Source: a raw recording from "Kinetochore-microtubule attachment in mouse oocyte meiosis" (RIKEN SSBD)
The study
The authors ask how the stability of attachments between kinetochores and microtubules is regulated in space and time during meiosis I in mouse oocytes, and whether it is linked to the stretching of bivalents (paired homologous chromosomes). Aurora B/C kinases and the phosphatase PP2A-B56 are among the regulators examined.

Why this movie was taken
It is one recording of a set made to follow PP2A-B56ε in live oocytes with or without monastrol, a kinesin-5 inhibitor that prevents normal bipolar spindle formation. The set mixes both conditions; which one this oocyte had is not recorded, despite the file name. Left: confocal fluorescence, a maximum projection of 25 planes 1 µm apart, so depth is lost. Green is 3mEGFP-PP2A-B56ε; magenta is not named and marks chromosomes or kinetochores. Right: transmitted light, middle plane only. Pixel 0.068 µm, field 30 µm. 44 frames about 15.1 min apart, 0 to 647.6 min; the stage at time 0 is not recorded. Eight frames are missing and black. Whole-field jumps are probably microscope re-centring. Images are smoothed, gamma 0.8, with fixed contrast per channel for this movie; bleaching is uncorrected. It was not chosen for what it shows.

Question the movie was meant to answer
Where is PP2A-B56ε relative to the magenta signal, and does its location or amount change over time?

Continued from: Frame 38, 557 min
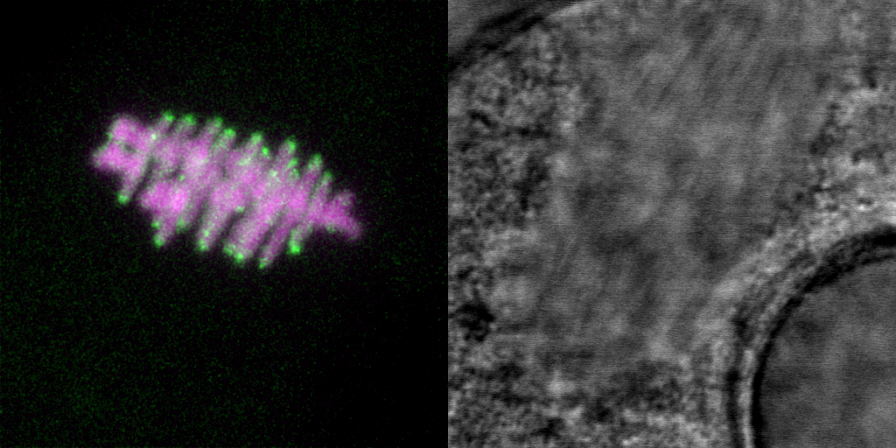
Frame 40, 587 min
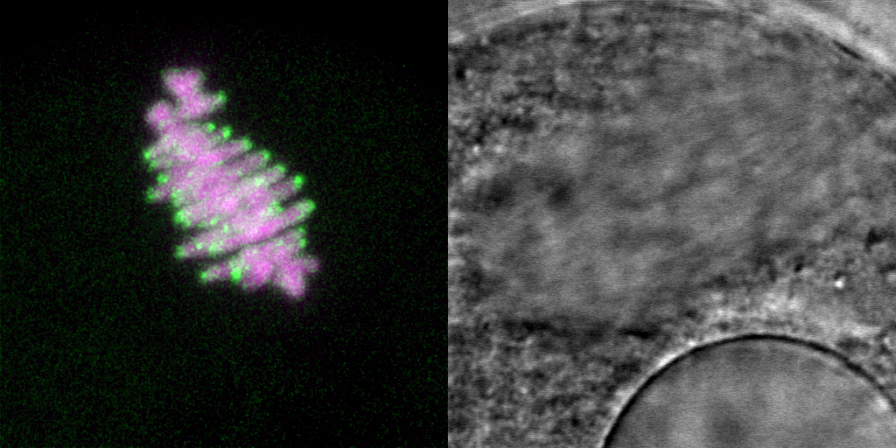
The oocyte is holding metaphase I, with its bivalents still joined and no sign of anaphase. The plate is most regular at 572 min, when PP2A-B56ε foci form two clear facing rows. By 587 min the end bivalents are more staggered, and a lobed body at one end, with a focus at one tip, sits slightly apart. Small positional adjustments therefore probably continue, although a changed viewing angle could produce the same effect.

The rods turn by another 40° or so, and the inclusion and oocyte surface turn with them. The plate stays about 10 µm from the inclusion, so the whole oocyte is rotating rather than the spindle migrating.

Most rods span a similar 8 µm or so. One thin body approaches 9-10 µm, but foci partway along it suggest overlapping bivalents, not exceptional stretching. The brightest focus persists near the plate's edge, and tip foci stand out about as much as before, though the brightest now saturate the display and could hide further gain. PP2A-B56ε is thus maintained on aligned kinetochores, as expected if it helps preserve their attachments. The diffuse arm pool still grows, by about a quarter over this half hour, well beyond the slight brightening of the chromatin marker.

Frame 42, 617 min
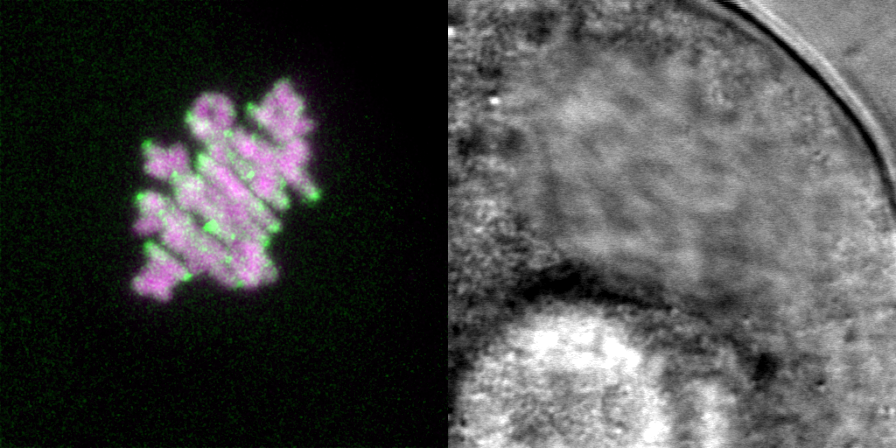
The oocyte remains in metaphase I with its homologues joined, but the plate now projects as a staggered band rather than a level one. Depth along the rods grows from about 8-9 to 12 µm while the band stays about 17-18 µm long. Continued attachment correction could do this. However, the whole oocyte is still turning: the rods, cell surface and inclusion swing together by about 60-65°, and the inclusion changes from a dark-rimmed disc to a bright one, as if sectioned at another depth. Tilt may therefore account for much of the stagger.

At 602 min two T-shaped bodies lie end to end at one edge, each carrying PP2A-B56ε at both ends of a 4 µm base. They could be mistaken for separated homologues, but sister kinetochores normally sit much closer in meiosis I, so these are probably two intact bivalents, displaced toward opposite poles. By 617 min more compact bodies project poleward, one ring-shaped, as with two chiasmata. Long central rods persist, so there is no anaphase.

PP2A-B56ε remains at many tips, but its two rows have broken up, and the arm pool edges higher. A very bright focus, probably the persistent one, now projects inside the band; rotation could place it there without any movement of its bivalent.

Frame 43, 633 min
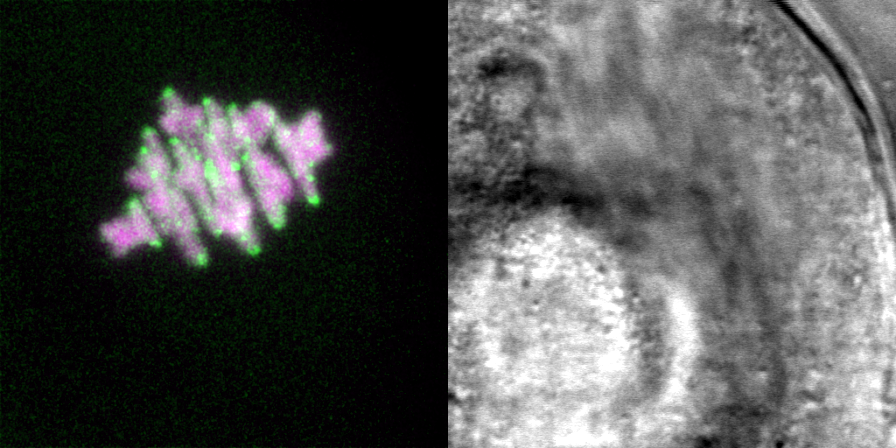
The oocyte stays in metaphase I, and its bivalents again sit in a more ordered ladder, although the plate is still not level. Long rods of about 8.5-10 µm, some perhaps lengthened by overlap, carry PP2A-B56ε at their ends. These foci restore two facing but uneven rows, as expected of homologues still joined and pulled toward opposite poles. The compact body at one end remains offset, with foci about 3 µm apart, and a rounded body still lies near the opposite poleward edge.

Rods, plate and fine fibres turn together by very roughly 10-30°, and the inclusion shifts in the same sense and looks sectioned differently, so the oocyte is probably rotating in depth too, and its plate's apparent order changes with the view.

PP2A-B56ε shows no clear gain or loss on tips or arms. Imperfect attachment can delay anaphase through the spindle checkpoint, but in other oocytes one or a few misaligned bivalents do not stop division, and several tensionless kinetochores are thought necessary [PMC3898714]. The one or two offset bodies here are therefore a weak explanation for the continued arrest, unless attachment faults extend to bivalents that look aligned; neither is tested.

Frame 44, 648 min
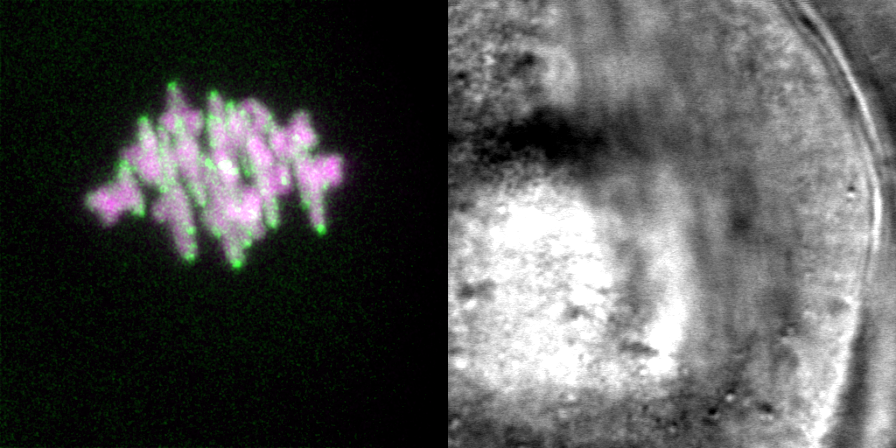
The oocyte ends the recording still in metaphase I, with homologues joined and the plate uneven. The ladder loosens again: bodies at one end that overlapped at 633 min now resolve into a compact one and a separate bivalent with a tapered end reaching poleward, while the band stays about 12 µm deep. The compact body at the opposite end stays offset, its foci still about 3 µm apart. Rods and plate turn together by roughly 15-20°, and the inclusion again looks sectioned differently, so rotation in depth could cause much of the staggering.

PP2A-B56ε still marks the rod ends facing both poles. The brightest spot within the band is now equally bright in the chromatin marker, so it may be overlapping material and is no longer a safe sighting of the persistent focus.

Across the movie, the phosphatase went from largely excluded from the nucleus to the first faint foci at about 105 min, before bivalents visibly stretched. The foci strengthened as bivalents oriented and then held from about 407 min, while a separate pool on the arms kept rising into the last hour. The tip signal fits progressive stabilisation against Aurora B/C, but the movie measures neither attachment stability nor what recruits the phosphatase, and anaphase is never seen.

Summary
In meiosis I, kinetochores must grip microtubules so that each bivalent is pulled toward both poles. From other work, Aurora B/C loosens attachments and PP2A-B56 opposes it. This oocyte probably broke down its nucleus between 0 and 15 min, when PP2A-B56ε entered the nuclear space, and its condensing bivalents scattered into an open array by 60 min. They were rearranged without a plate through 136 min. From 151 to 196 min bivalents elongated along a shared axis, implying a bipolar spindle and making effective monastrol inhibition unlikely. Congression was slow and uneven: bivalents oriented before reaching the middle, and outliers joined between about 377 and 467 min. The plate levelled by 557 min, then looked staggered from 602 min, probably in large part because the whole oocyte rotated. PP2A-B56ε foci appeared faintly by 105 min, before visible stretching, numbered about 40 by 226 min, and strengthened until about 407-422 min. A diffuse signal on the arms rose from about 256 min almost to the end. Homologues were still joined at 648 min, so anaphase was not seen.

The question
The movie answers this largely. PP2A-B56ε was weak over the nucleus at 0 min and even across chromosomes and cytoplasm at 15 min. About a dozen faint foci stood above noise at 105 min, and about 40 by 226 min, matching the kinetochores of 20 bivalents. By 256 min they marked bivalent tips, often as opposed pairs along the spindle axis, and later lined both sides of the plate. Their contrast levelled off from about 407 min, while signal along the arms kept rising. Both location and local amount therefore changed. The second marker is probably chromatin, and no kinetochore marker shows whether foci lie at kinetochores or neighbouring centromeres, where B56ε may bind Sgo2 [PMC6398977]. Projection, late saturation, uncorrected bleaching, missing frames and unrecorded treatment prevent true kinetics or a monastrol comparison. Recruitment began before stretching, but causation is untested.

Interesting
1. One kinetochore became especially rich in PP2A-B56ε by 226 min while its bivalent lay outside the main group, and its partner was weaker at 271 min. Attachment history or receptor abundance may differ between homologues. The asymmetry is fairly clear, but lasting identity is only probable and fails at 648 min, when the brightest spot is equally bright in chromatin. Dense 3D tracking with a kinetochore marker and a cold-stability assay could test this.

2. PP2A-B56ε spread along the arms, its excess over cytoplasm growing about tenfold from 256 to 648 min while chromatin marker density rose by only about a fifth. Bleed-through is therefore unlikely; in a sibling oocyte a similar arm signal vanished around division while the marker stayed. In other oocytes Sgol2, which binds PP2A, leaves the arms by metaphase I but stays when Cdk1 is too active early, and a mutant that stays there hinders chiasma resolution [PMC5457479]. The rise is well supported; its cause, including overexpression, is open. Staining endogenous B56ε and Sgol2 and varying expression would test it.

3. Bivalents carried opposed foci and aligned axes hours before levelling, and the oocyte stayed in metaphase over ten hours after probable nuclear breakdown. Three sibling oocytes, of unrecorded treatment, divided at about 390, 410-440 and 530-555 min of their recordings. A few misaligned bivalents do not usually stop anaphase [PMC3898714], so hidden attachment faults, or excess phosphatase, are possible explanations, both speculative. Imaging MAD2 and securin, inhibiting MPS1, and comparing expression levels would test them.

